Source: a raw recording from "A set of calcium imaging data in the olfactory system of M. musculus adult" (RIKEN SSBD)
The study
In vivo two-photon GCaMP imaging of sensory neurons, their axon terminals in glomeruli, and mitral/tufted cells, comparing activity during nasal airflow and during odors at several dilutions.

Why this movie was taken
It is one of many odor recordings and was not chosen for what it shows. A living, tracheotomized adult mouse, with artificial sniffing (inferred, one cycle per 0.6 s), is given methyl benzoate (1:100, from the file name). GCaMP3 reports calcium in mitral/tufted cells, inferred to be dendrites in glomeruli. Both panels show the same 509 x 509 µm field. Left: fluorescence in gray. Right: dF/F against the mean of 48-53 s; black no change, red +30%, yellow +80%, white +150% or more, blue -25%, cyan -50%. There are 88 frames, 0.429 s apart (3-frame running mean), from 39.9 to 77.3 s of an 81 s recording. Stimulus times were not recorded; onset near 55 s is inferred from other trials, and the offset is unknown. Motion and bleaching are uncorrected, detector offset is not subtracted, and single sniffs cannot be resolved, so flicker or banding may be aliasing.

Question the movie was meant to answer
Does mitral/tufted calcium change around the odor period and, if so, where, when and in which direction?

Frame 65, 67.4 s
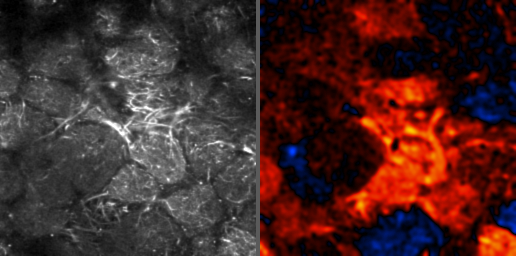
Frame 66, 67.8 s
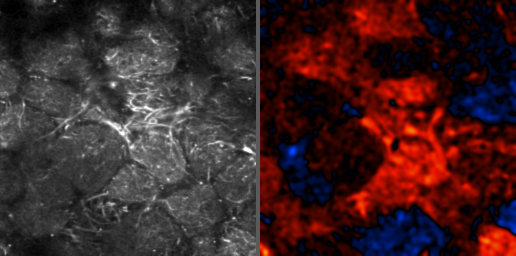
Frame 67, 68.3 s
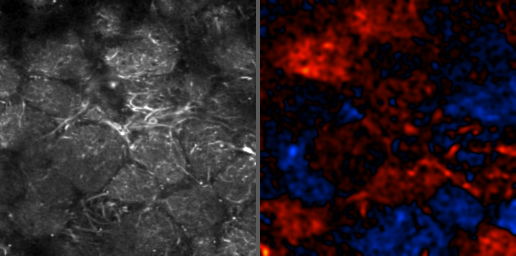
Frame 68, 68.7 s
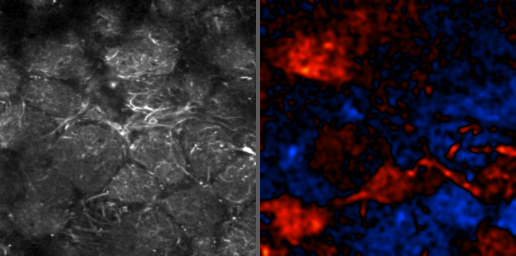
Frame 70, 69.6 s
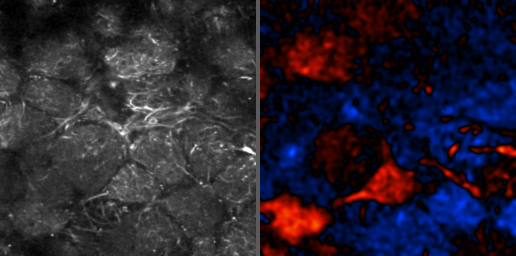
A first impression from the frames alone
An off-only glomerulus whose rise begins in the same frame step as the shared fall. Tufts stay near reference while most neighbors are excited. They read about +9%, +16%, +20% and +20% at 67.4, 67.8, 68.3 and 68.7 s, then fade by 71.7 s. Inference: a step seen through a three-frame mean climbs over three frames, so the true rise may be abrupt and share the start of the leaders' fall within about one frame. That leaves little room for a slow rebound. It suggests immediate release from inhibition, an odor-inhibited receptor, or a response to the valve or flow change. No visible calcium deficit was present to be released, so inhibition would have to be hidden by balanced excitation or a GCaMP3 floor. The rise recurs in the two other trials per the summary.

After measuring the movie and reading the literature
One scent glomerulus lights up when odor ends
In one mouse smelling methyl benzoate, one glomerulus in the olfactory bulb that barely responds late in the odor brightens for about two seconds just as its neighbors switch off, in all three recordings; why it does so is untested.

When methyl benzoate ends, most of this field switches off together. One upper-left glomerulus does the reverse. It sits about 1-2% above baseline through most of the odor, then brightens by 15-18% for roughly two seconds. This happened in 3 of 3 recordings of this field. It is one glomerulus in one mouse, and I claim nothing wider. The response stays inside one outline while the surround falls, the image shifts by at most 0.3 pixel, and each trial's tuft pattern is predicted by the other two (r 0.82-0.88). Three-frame averaging can smear its start by a frame but cannot make it.

What is missing comes before any mechanism: there are no blank valve switches, concentration traces, dilutions, receptor-terminal recordings or inhibitor experiments here. The cause is therefore untested.

The timing is firm only at the midpoint. Half-rise and the pooled leaders' half-fall agree within about 0.2 frame in 3 of 3 trials. Whether the rise is abrupt, or starts first, is not settled. I first read a creep before the fall in the three-trial average. Checked trial by trial against its own drift, it is absent in trial 4, weak in trial 5 and visible at frame 63 in trial 6. Ramps fit slightly better than steps in two trials. So the reader's abrupt shared start is possible but not shown.

The same caution applies to a hidden deficit. Projecting on the tuft pattern, to remove smooth scatter, gives a dip of 6-8% of the off peak in frames 37-41. It beats displaced templates in 2 of 3 trials, and lasts beyond that only in trial 4; baseline drift is similar in size. An indicator with little room below baseline could hide suppression (compare PMC6597857), but that is inference.

My best explanation, at about even odds, is release from inhibition or balance when odor goes. A glomerulus preferring low concentrations is the main rival; such dose curves are common (PMC11908152). A switch-off airflow transient is less likely because nothing similar appears at switch-on, but it is not excluded. Receptor recovery alone would not overshoot so far. Slow rebound is disfavored by the lack of delay. The bottom-left glomerulus, half-rising 2.6-3.0 frames later, shows that off timing differs between glomeruli.

Off responses are known: mitral cells occasionally show them (PMC4219419), as do juxtaglomerular neurons (PMC3578271), and some mitral/tufted cells signal decrements (PMC6397952). What is left as new is one whole-glomerulus example timed against its neighbors. The source paper could not be opened, so whether it plots this is unknown.

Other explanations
1. Low-concentration preference as the main cause (about 25%): a high-affinity glomerulus suppressed at high dose and driven as residual odor clears. For: rise-then-fall dose responses are common in mitral/tufted glomeruli (PMC11908152); hint of early rise in trials 6 and, weakly, 5. Against: no positive tuft-pattern transient at odor onset (it is slightly negative), though a fast onset could hide one; no early rise beyond trend in trial 4. Untested: dilutions.

2. Valve or airflow transient at switch-off (about 12%). For: valve times unknown, no blank trials. Against: no matching positive tuft signal at switch-on, and glomeruli differ in latency. An off-only flow change is not excluded.

3. Receptor-level inhibition with rebound in sensory neurons (about 8%). For: airflow-driven baseline could be suppressed. Against: recovery alone cannot overshoot ten times beyond the doubtful dip. Untested: terminals.

4. Slow intrinsic rebound alone (about 4%). Against: no delay between UL half-rise and leaders' half-fall.

5. Artefact (about 1%). Against: shift at most 0.3 px with no step; surround falls; pattern repeats.

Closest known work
Nearest: PMC4219419 (opened, passages): mitral cells 'occasionally showed off-responses', citing earlier work, and none in almost 1000 external tufted cell-odor pairs. Same: off response in bulb output cells by two-photon calcium imaging. Differs: single cells; no timing against neighboring glomeruli in the passages read. Left as new: one whole-glomerulus example, timed within about 0.2 frame of the pooled leaders' half-fall in 3 of 3 trials.

PMC3578271 (opened, passages): juxtaglomerular neurons with calcium rises at odor offset that follow stimulus duration. Differs: not mitral/tufted tufts.

PMC6397952 (opened, passages): some mitral/tufted cells signal concentration decrements. Differs: spikes of individual cells, no glomerular imaging.

PMC11908152 (opened, passages): many mitral/tufted glomeruli rise then fall with concentration, attributed to inhibition. Differs: no hits for odor-offset wording.

PMC6597857 (opened, passages): suppression under artificial inhalation depends on baseline to be seen with GCaMP6f.

PMC8059884 (opened, passages): diverse glutamate dynamics onto tufts; no off-only response in the passages seen.

PMC3610170 (opened, passages): apparent offset responses from sniff bursts in awake mice.

PMC8127944, PMC5719977 and PMC13116878 (opened, passages): no off-only glomerulus found in the passages seen.

PMC7335155 (abstract only): receptor antagonism in mouse sensory neurons.

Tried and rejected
- Early creep before the fall as a general finding: my first reading, withdrawn. Trial 4 lies on its own slow drift; trial 5 is about +1.7 SD; only trial 6 frame 63 stands out, about +4 SD.
- Hidden deficit as a firm finding: withdrawn. It beats displaced templates at frames 37-41 in 2 of 3 trials and later in 1 of 3.
- Step against ramp: ramps fit slightly better in trials 5 and 6; nearly equal in trial 4 (rms 0.77 step, 0.74 intermediate, 0.80 slow). Not decisive.
- Unaveraging: leaders too noisy (sniff aliasing amplified), not used for timing.
- 3-SD leader threshold found no frame, so half-times used.
- Brightness-slope test for suppression: also negative before and after odor, not relied on.
- Motion and scatter: rejected.
- Processing: 3-frame averaging (lag correlations 0.5-0.6, 0.2, then negative) widens the rise to about three frames and can pull its visible start one frame early. It cannot create an opposite-sign local event lasting about 5 frames. The 48-53 s reference and detector offset scale amplitude only; raw frames and valve times are absent.

